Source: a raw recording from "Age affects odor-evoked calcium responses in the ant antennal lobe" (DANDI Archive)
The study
The authors image odour responses in the antennal lobes of living clonal raider ants (Ooceraea biroi) and ask whether odour coding differs between young, nurse-like ants (about two weeks) and older, forager-like ants (about two months).

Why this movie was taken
It is one of many trials with five general odorants, two alarm pheromones or solvent; odours were at 3% or 48% in paraffin oil. Here a 61-day-old clonal line B worker gets 3% propionic acid, a general odorant, triggered from 2.4 to 7.4 s. GCaMP6s in Orco-positive olfactory sensory neurons reports calcium in their axons in the glomeruli. Right antennal lobe; up is lateral, right anterior, though the picture may be rotated or mirrored. Top: mean of 4 planes 25-70 µm deep; bottom: 85-130 µm. Left: fluorescence, contrast set separately per row. Right: dF/F against the first 3 volumes (dark grey none, brighter a rise, black a fall). Two-photon, 40 volumes 1.21 s apart, 0-47.18 s; 0.385 µm per pixel. Only 8 of 33 planes are used, so some glomeruli are missed. Planes are aligned in x and y only; depth shifts can give mottling or flicker, and bleaching slow dimming.

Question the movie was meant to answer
Does calcium in the antennal lobe change around the odour, and if so where, when and for how long?

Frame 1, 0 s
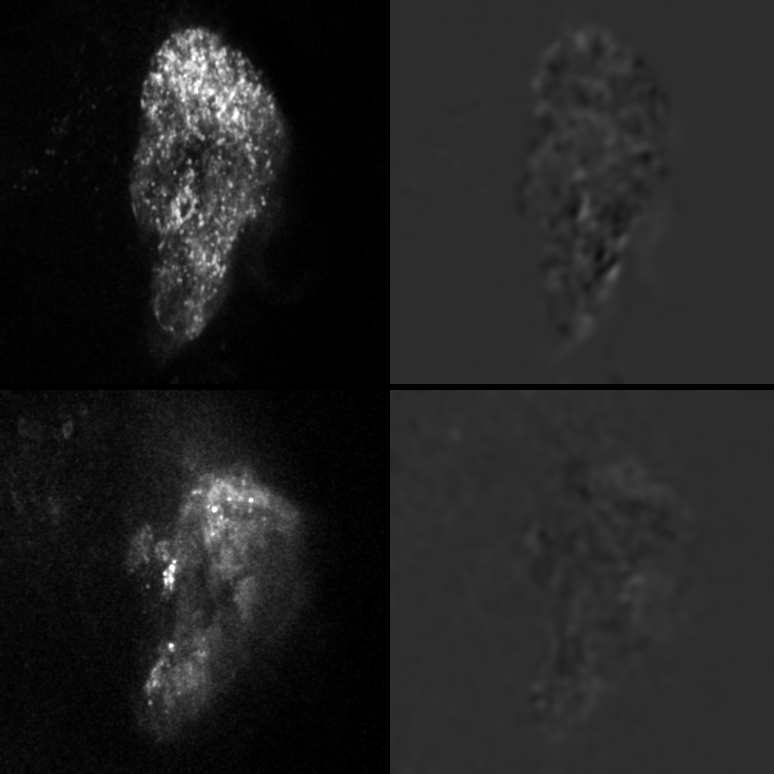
The right antennal lobe is at rest before the odour arrives. It is the ant's first olfactory relay, where Orco-positive sensory neurons from the antenna end in glomeruli, generally one receptor type to each. In insects generally, an odorant opens receptor-Orco channels on the antenna, spikes travel down the axons, and calcium enters their terminals and drives transmitter release onto projection neurons and local interneurons. GCaMP6s therefore reports the input to the lobe, not its output, and its slow decay will make brief calcium rises look longer.

The experiment asks which glomeruli 3% propionic acid recruits in this older, forager-aged worker, and for how long. Sparse or weak recruitment would not be surprising: in flies, many acids are sensed by ionotropic receptors that do not need Orco, and such neurons would be unlabelled here.

Sensory axons fill the superficial lobe with dense, punctate resting fluorescence, probably from terminals and varicosities, while the deeper neuropil looks more diffuse and has a few very bright spots. No glomerulus stands out in dF/F. This volume is part of its own baseline, so near-zero change is expected, and the paired light and dark streaks toward the lobe's narrow end fit slight tissue movement better than calcium.

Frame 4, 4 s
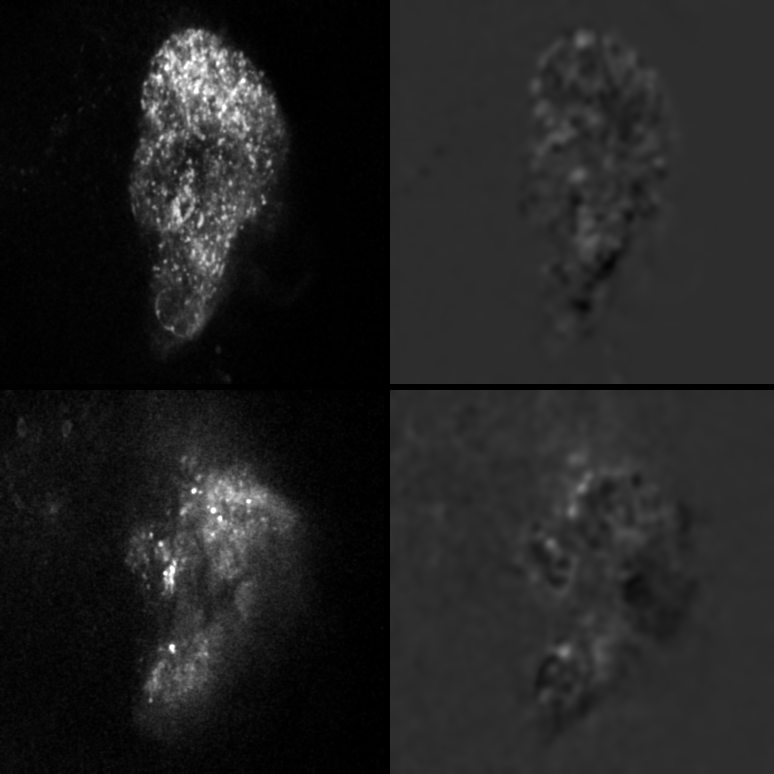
No glomerulus has clearly responded about 1.2 s after the odour trigger; instead, the tissue seems to have shifted in depth. Mottled rises and falls appear together in both depth ranges, whereas sensory axons recruited by the odour should brighten together and fill a whole glomerulus. In the deep neuropil, the rises are mostly small spots along its edge, where bright puncta absent or faint at rest have come into view, and the glomerular outline at the lobe's narrow superficial end has sharpened. Both fit different axon terminals entering the imaged planes.

One broad deep flank dims, probably for the same reason; fewer spikes in tonically active sensory neurons, or presynaptic inhibition, could also lower terminal calcium, but the simultaneous structural change makes that hard to claim. The shift comes just after the trigger, so the ant may have moved in response to the odour or air pulse, though one coincidence cannot show this. A small glomerular response could be hidden beneath the mottling, and odour delivery may also lag the trigger.

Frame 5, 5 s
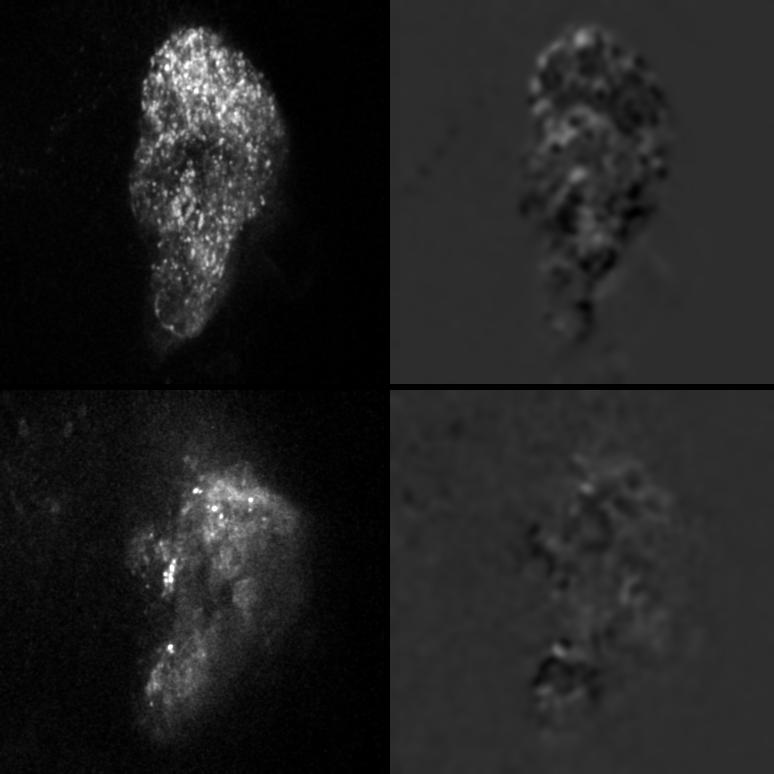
The sensory axons still show no clear glomerular rise about 2.4 s into the odour trigger, and the tissue is still moving in depth. The deep flank that had dimmed is back near its resting level, and most of the bright spots along the deep neuropil's edge have faded. Loss and return within one volume, alongside changing structure, favours displacement over the suppressed input I considered earlier, which might be expected to last while the odour is on.

Superficial mottling has strengthened, with rises and falls side by side, while the glomerular outline at the narrow end has blurred again. A curved band of rises in the mid-lobe persists from the previous volume, and a small, rounded deep patch beside the recovered flank looks slightly brighter. Either could be weak calcium entry into terminals of a few receptor types, but different axons entering the planes would look the same. A real response should hold its place and fade together after the odour ends.

A glomerulus-sized region on the superficial flank, bright at rest, has also dimmed by about 10% while the tissue around it has barely changed. Lower tonic calcium is possible there, but one volume amid this mottling cannot show it.

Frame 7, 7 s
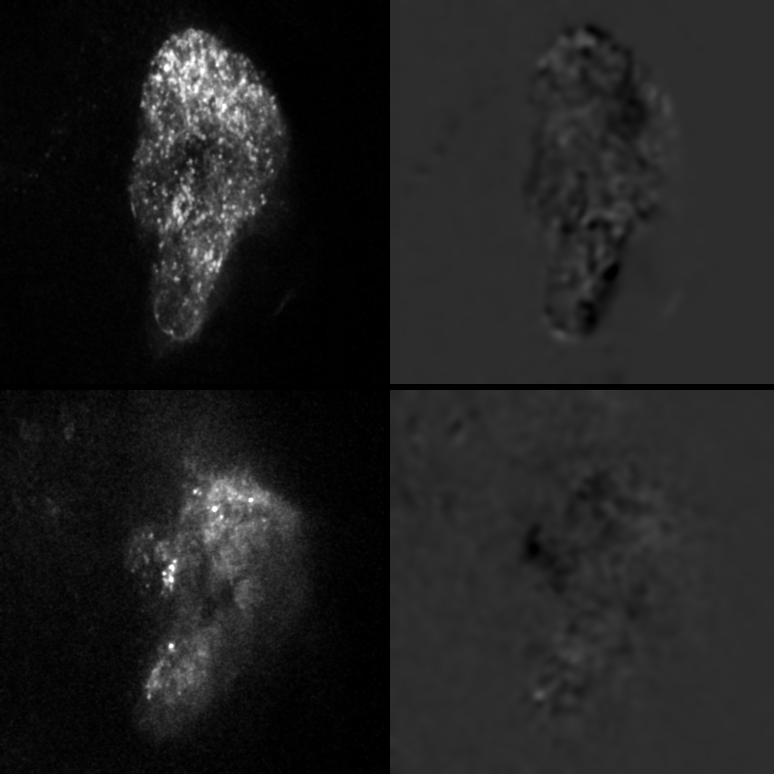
Sensory axons still show no convincing calcium rise almost 5 s into the trigger, just before it ends, but one compact fall now emerges. As mottling clears, a superficial flank region about 18 µm across, glomerulus-sized, lies about 12% below baseline while the tissue around it stays near rest. Its puncta keep their arrangement, whereas displaced terminals should be exchanged for others, so falling tonic calcium is a serious candidate. An odour can do this: in flies, inhibitory odours lower odorant-receptor activity and basal firing in sensory neurons (PMC5676773).

Both candidate rises from my last note have weakened. The curved mid-lobe band held through one more volume, then faded with its neighbouring falls, and the rounded deep patch lost its contrast. Terminals still driven by odour should have stayed bright, so tissue returning toward its starting depth explains both better. The return is incomplete: one side of the narrow superficial end is dimmer, and a small deep area beside the bright puncta remains below baseline.

In a young ant given 48% ethanol, responding terminals were already about half again brighter at this time. A strong, widespread rise is therefore unlikely in the imaged planes here; weak or unsampled glomeruli remain possible.

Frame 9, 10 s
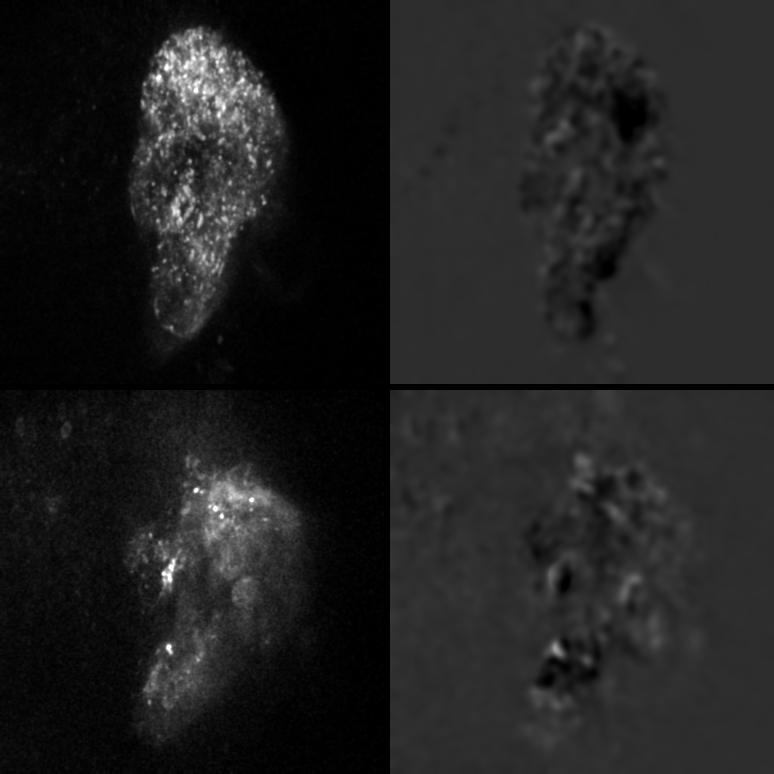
A compact superficial flank region keeps losing fluorescence after the odour trigger ends at 7.4 s, while the sensory axons show no glomerulus-wide calcium rise. The region is about 17% below baseline at 8 s, when the rest of the superficial lobe is almost back in place and the region's own puncta keep their pattern, and about 24% below by 10 s. Lower tonic firing or presynaptic inhibition therefore explains it better than displacement, though a slow shift in depth could contribute. The fall began during the odour, but one trial cannot show that the odour caused it.

The deep lobe has moved again: by 8 s, rises and falls reappear there side by side, and they strengthen by 10 s. The narrow deep end is mostly darker but has bright spots at its margins, and the bright puncta mid-lobe form a paired light and dark edge, as shifted axon terminals would.

The small, rounded deep glomerulus I considered earlier now has a crisp outline, but only a crescent of it brightens. Calcium entering the terminals of one receptor type should fill it more evenly, so displacement is likelier, though a weak late response cannot be excluded. Movement near both trigger onset and offset hints that the ant, or the preparation, reacts to the odour or airflow switching.

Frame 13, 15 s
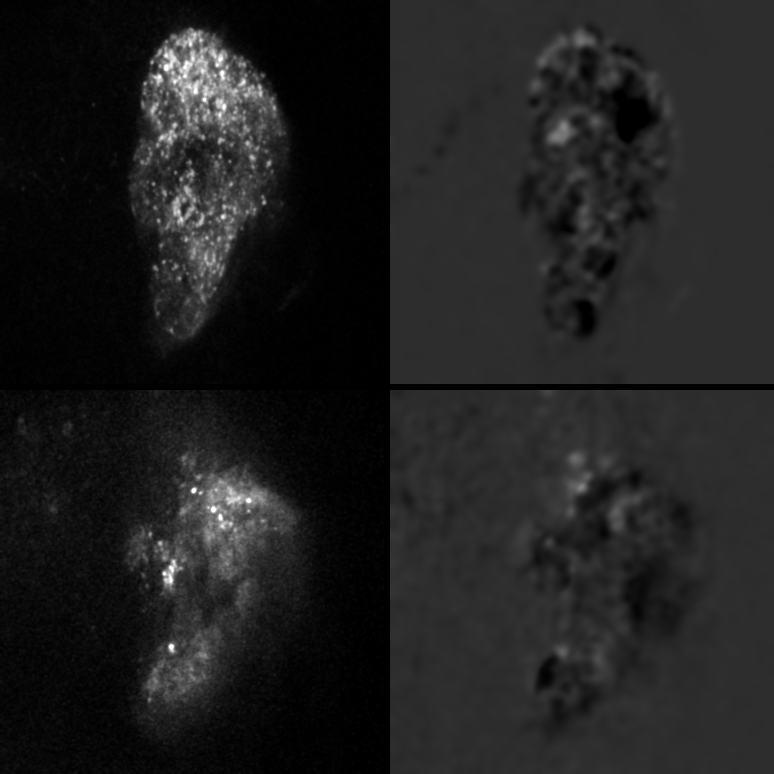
The superficial flank region keeps dimming for seconds after the odour trigger ends, while the sensory axons still show no clear calcium rise to propionic acid. It sinks from about 24% below baseline at 10 s to about 30% by 15 s, against about 6% in the tissue around it, and its puncta stay in a similar arrangement. Calcium falling in the terminals of one glomerulus fits this best. Reduced tonic firing or presynaptic inhibition could cause it, but growth well past odour offset makes a direct, brief effect of propionic acid uncertain; a spontaneous decline would look the same. One side of the narrow end darkens too, but there the pattern of puncta changes, as displaced terminals would make it.

A mid-lobe patch, faint at 10 s, brightens by 11 s and stays up through 15 s. Its terminals could be taking in calcium late or rebounding after the odour, but its brightness rises and falls with the mottling around it, so a depth shift is likelier.

Deeper, the rounded glomerulus loses its outline and only partial brightening, and the flank around it dims by 15 s, while the narrow end's fall partly recovers. These opposing changes fit different terminals entering the planes. Movement this late weakens my suggestion that it follows odour switching.

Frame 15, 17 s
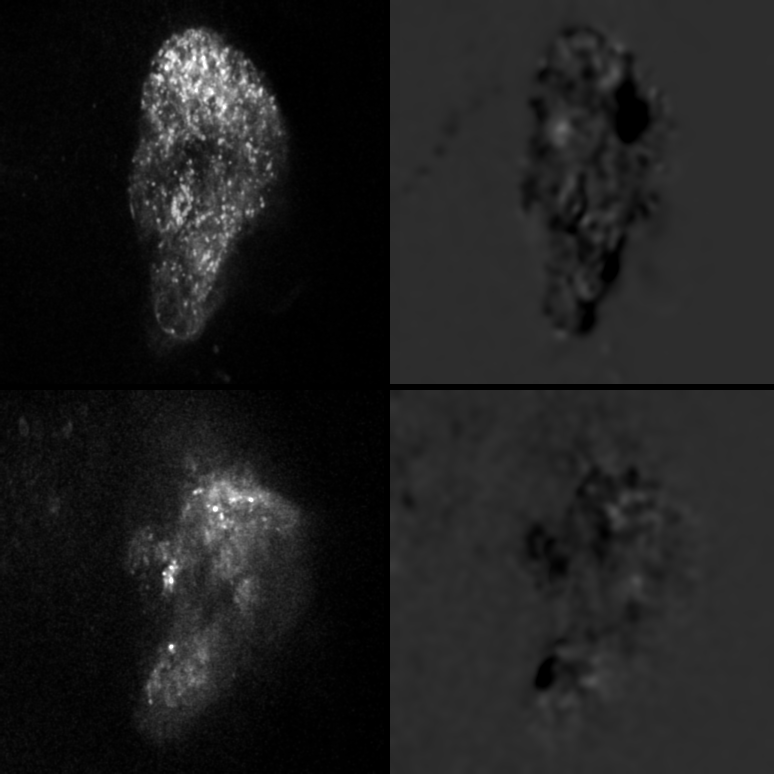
The lobe appears to settle back toward its starting depth, and the sensory axons still show no clear calcium rise to propionic acid. The broad deep flank that was dim at 15 s recovers within one volume, as it did early in the trial, which again favours displacement over suppressed input. Superficial mottling peaks at 16 s, then drops sharply by 17 s. The mid-lobe patch weakens with it but keeps its place, so slow calcium clearance after a late rise is possible; because neighbouring falls fade too, tissue return explains it better.

The superficial flank patch does not follow that return. It stays about 30% below baseline as its surroundings calm, which strengthens the case for lower tonic calcium in those terminals, through reduced firing or presynaptic inhibition. Bleaching should have dimmed its neighbours similarly, and it has not. However, a dark strip now runs down the same flank toward the narrow end, as a residual tilt or shift would produce, so the edges of the patch may still be positional. A small dark deep patch at the narrow end's edge also persists, but its puncta change more, so its cause is less clear.

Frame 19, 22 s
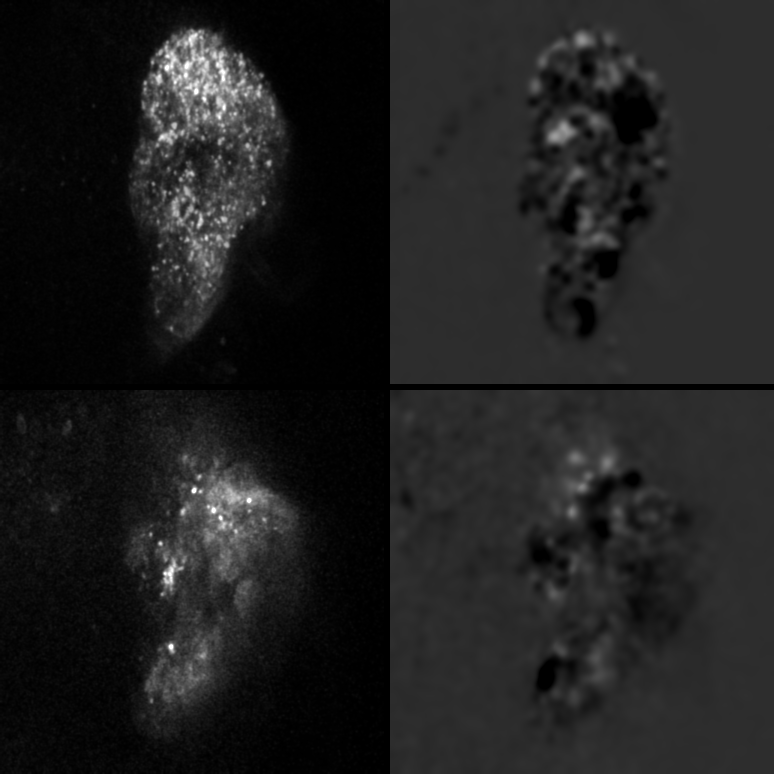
The lobe did not settle as I suggested at 17 s: it drifts away from its starting depth again, and the sensory axons show no calcium rise to the odour almost 15 s after offset. Superficial mottling rebuilds volume by volume, and the glomerular outline at the narrow end dissolves. At the deep neuropil's broad end, a cluster of spots rises steadily from about 19 s, next to a dark band. New bright puncta appear there in the fluorescence too, so axon terminals are probably entering the imaged planes rather than filling with calcium.

The mid-lobe patch brightens again, reaching about 1.4 times its resting level at 22 s. Slow clearance cannot produce a second rise, so that idea weakens; spontaneous firing is possible, but its waxing and waning with the mottling favours displacement. The superficial flank patch behaves differently: its margins broaden with the drift, but its mean stays near 35% below baseline as mottling nearly doubles. That steadiness fits a lasting fall in terminal calcium better than displacement. The broad deep flank dims, recovers by 21 s, then dims again, too erratic for sustained inhibition.

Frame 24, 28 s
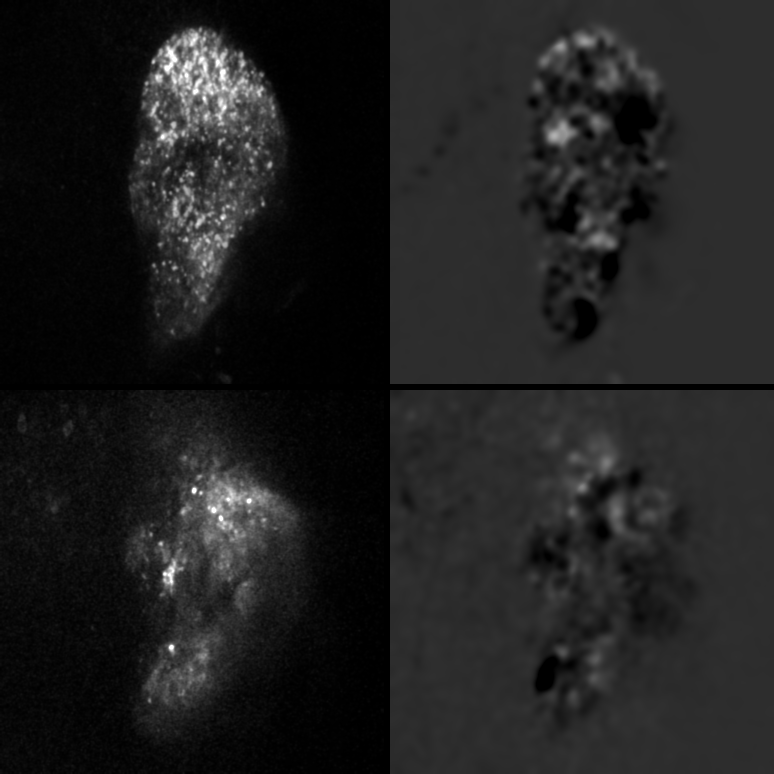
The sensory axons show no calcium rise to propionic acid up to 20 s after offset, and the lobe's slow drift has levelled off. The superficial pattern barely changes: the mid-lobe patch stays bright and the narrow end stays dark, as expected if the tissue has come to rest at a new depth. That is likelier for these than altered calcium held for so long. The flank patch also stays dark, but it reached this level before the lobe came to rest, so lower tonic calcium remains the better reading there. It may be starting to recover, from about 35% to 30% below baseline.

Deeper, a faster movement continues. The broad flank recovers at 24 s as the small, rounded glomerulus beside it brightens, and both reverse by 25 s. A spontaneous burst in one receptor type could light that glomerulus, but GCaMP6s would probably outlast one volume, and the flank's matching reversal favours displacement. Breathing or haemolymph pumping, sampled too slowly to follow, might drive this.

A ring and neighbouring crescent at the deep broad end strengthen slightly and persist; their rim-like shape suggests displaced glomerular borders rather than terminals filling with calcium.

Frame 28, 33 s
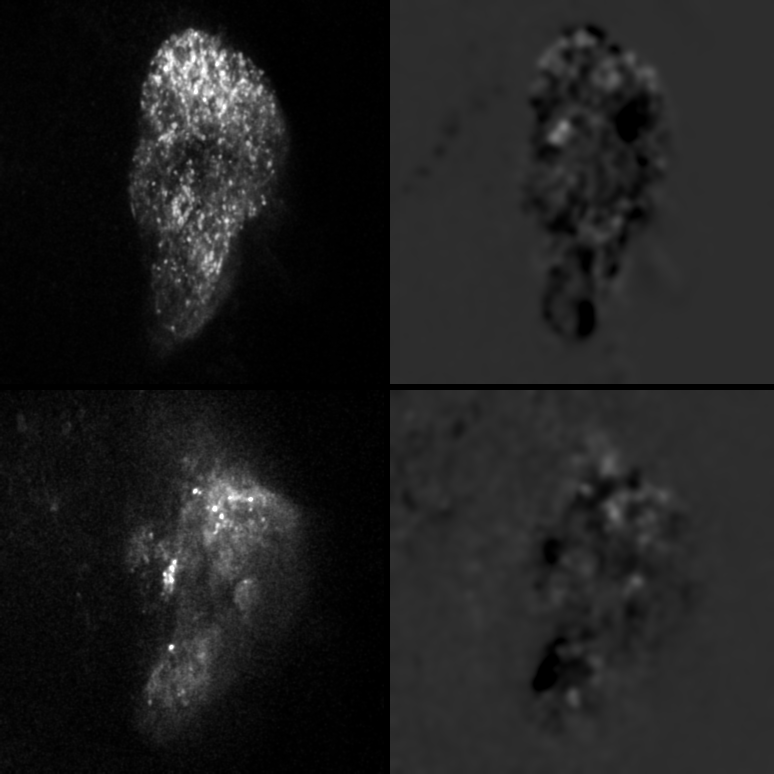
The lobe leaves the depth where it had seemed to rest and moves back toward its starting position, while the sensory axons still show no calcium rise to propionic acid 25 s after offset. Superficial mottling holds to about 30 s, starts to change at 31 s and drops sharply by 33 s, so the rest I inferred at 28 s was only a plateau. The mid-lobe patch shrinks along with neighbouring falls, again as displaced terminals would.

Deeper, the broad flank recovers by 31 s and the small, rounded glomerulus brightens along part of its border, then partly fades. This repeats their earlier pairing, so the glomerulus probably moves through the planes rather than firing in bursts. The ring at the broad end weakens.

Two falls resist this return. The superficial flank patch recovers only gradually, from 30% to about 24% below baseline, most of it before the sharp drop in mottling; slowly recovering tonic calcium fits that pace better than tissue snapping back. The deep patch at the narrow end's edge lengthens, and incomplete realignment or a tilt could explain it as well as lower calcium.

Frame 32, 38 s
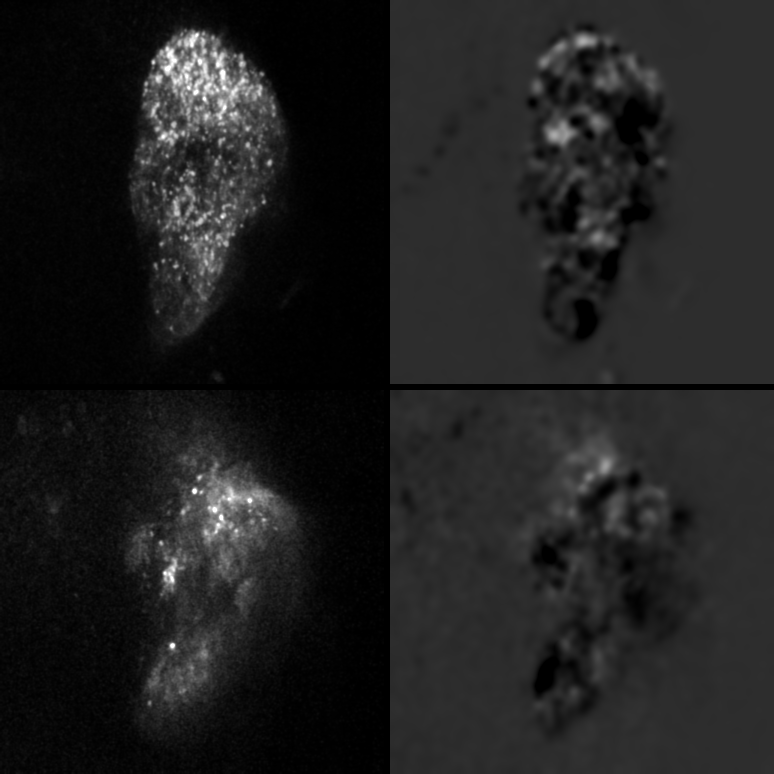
The sensory axons still show no calcium rise to propionic acid 30 s after offset, and the lobe drifts away from its starting depth again, so the return I described at 33 s was brief. Superficial mottling rebuilds over several volumes: the mid-lobe patch regains its strength and gains a bright neighbour from 35 s, while the margins of the dark flank patch broaden and its strip toward the narrow end deepens. Rises and falls growing together again fit displaced terminals better than calcium entry. The flank patch's mean level hardly follows, holding 22-24% below baseline throughout, so its lasting fall still looks more like lower calcium than position.

The broad deep flank dims at 35 s, recovers at 36 s and dims again by 38 s. The small, rounded glomerulus brightens partly at 36 s, then loses contrast, repeating their pairing and supporting a faster, possibly pulsatile movement on top of the drift.

At the deep broad end, the ring sharpens again, and rises beyond the dark band strengthen as bright puncta appear there, probably axon terminals entering the planes. The narrow-end deep patch stays dark; lower tonic calcium remains possible but unsupported.

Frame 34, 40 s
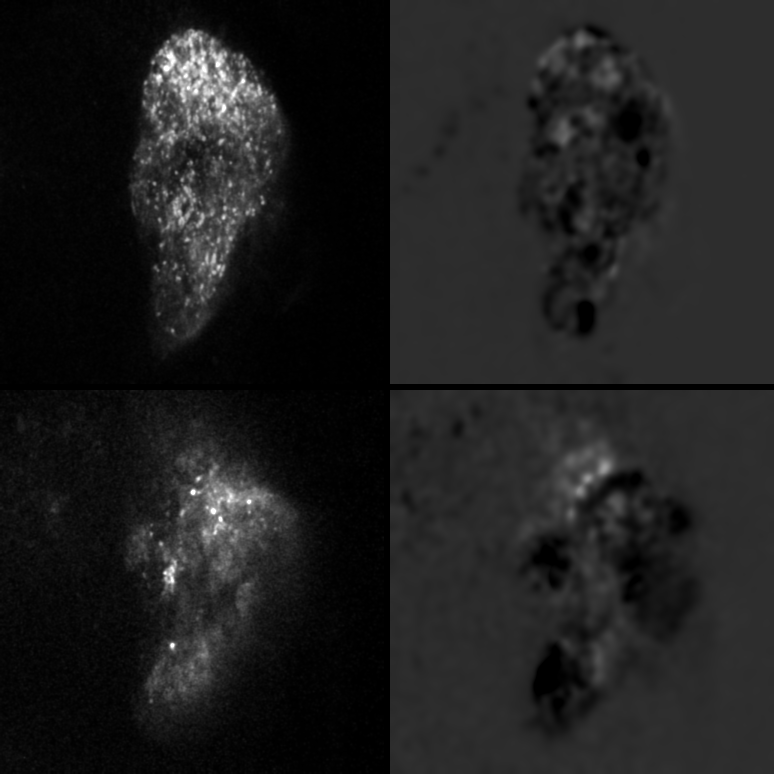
The superficial and deep parts of the lobe now change in opposite directions, and the sensory axons still show no calcium rise to propionic acid more than 32 s after offset. Superficial mottling weakens slightly at 39 s, then drops sharply by 40 s: the mid-lobe patch fades, as expected if this tissue nears its starting depth. The dark flank patch has shrunk at its margins, but its core persists about 18% below baseline with its puncta still in their resting arrangement, so lower tonic calcium that is slowly recovering remains the better reading there. The dark narrow end also persists, but its puncta have changed and it is probably displaced.

Deeper, the broad flank recovers at 39 s while the small, rounded glomerulus brightens along one border. Both reverse by 40 s, and the flank, the area around the mid-lobe puncta and the narrow-end patch all darken. Widespread inhibition could dim these terminals, but the broad-end spots strengthen simultaneously and the flank again reverses within one volume, favouring displacement. My earlier descriptions of the lobe moving as one were too simple; it probably tilts or deforms, or pulses between successive planes.

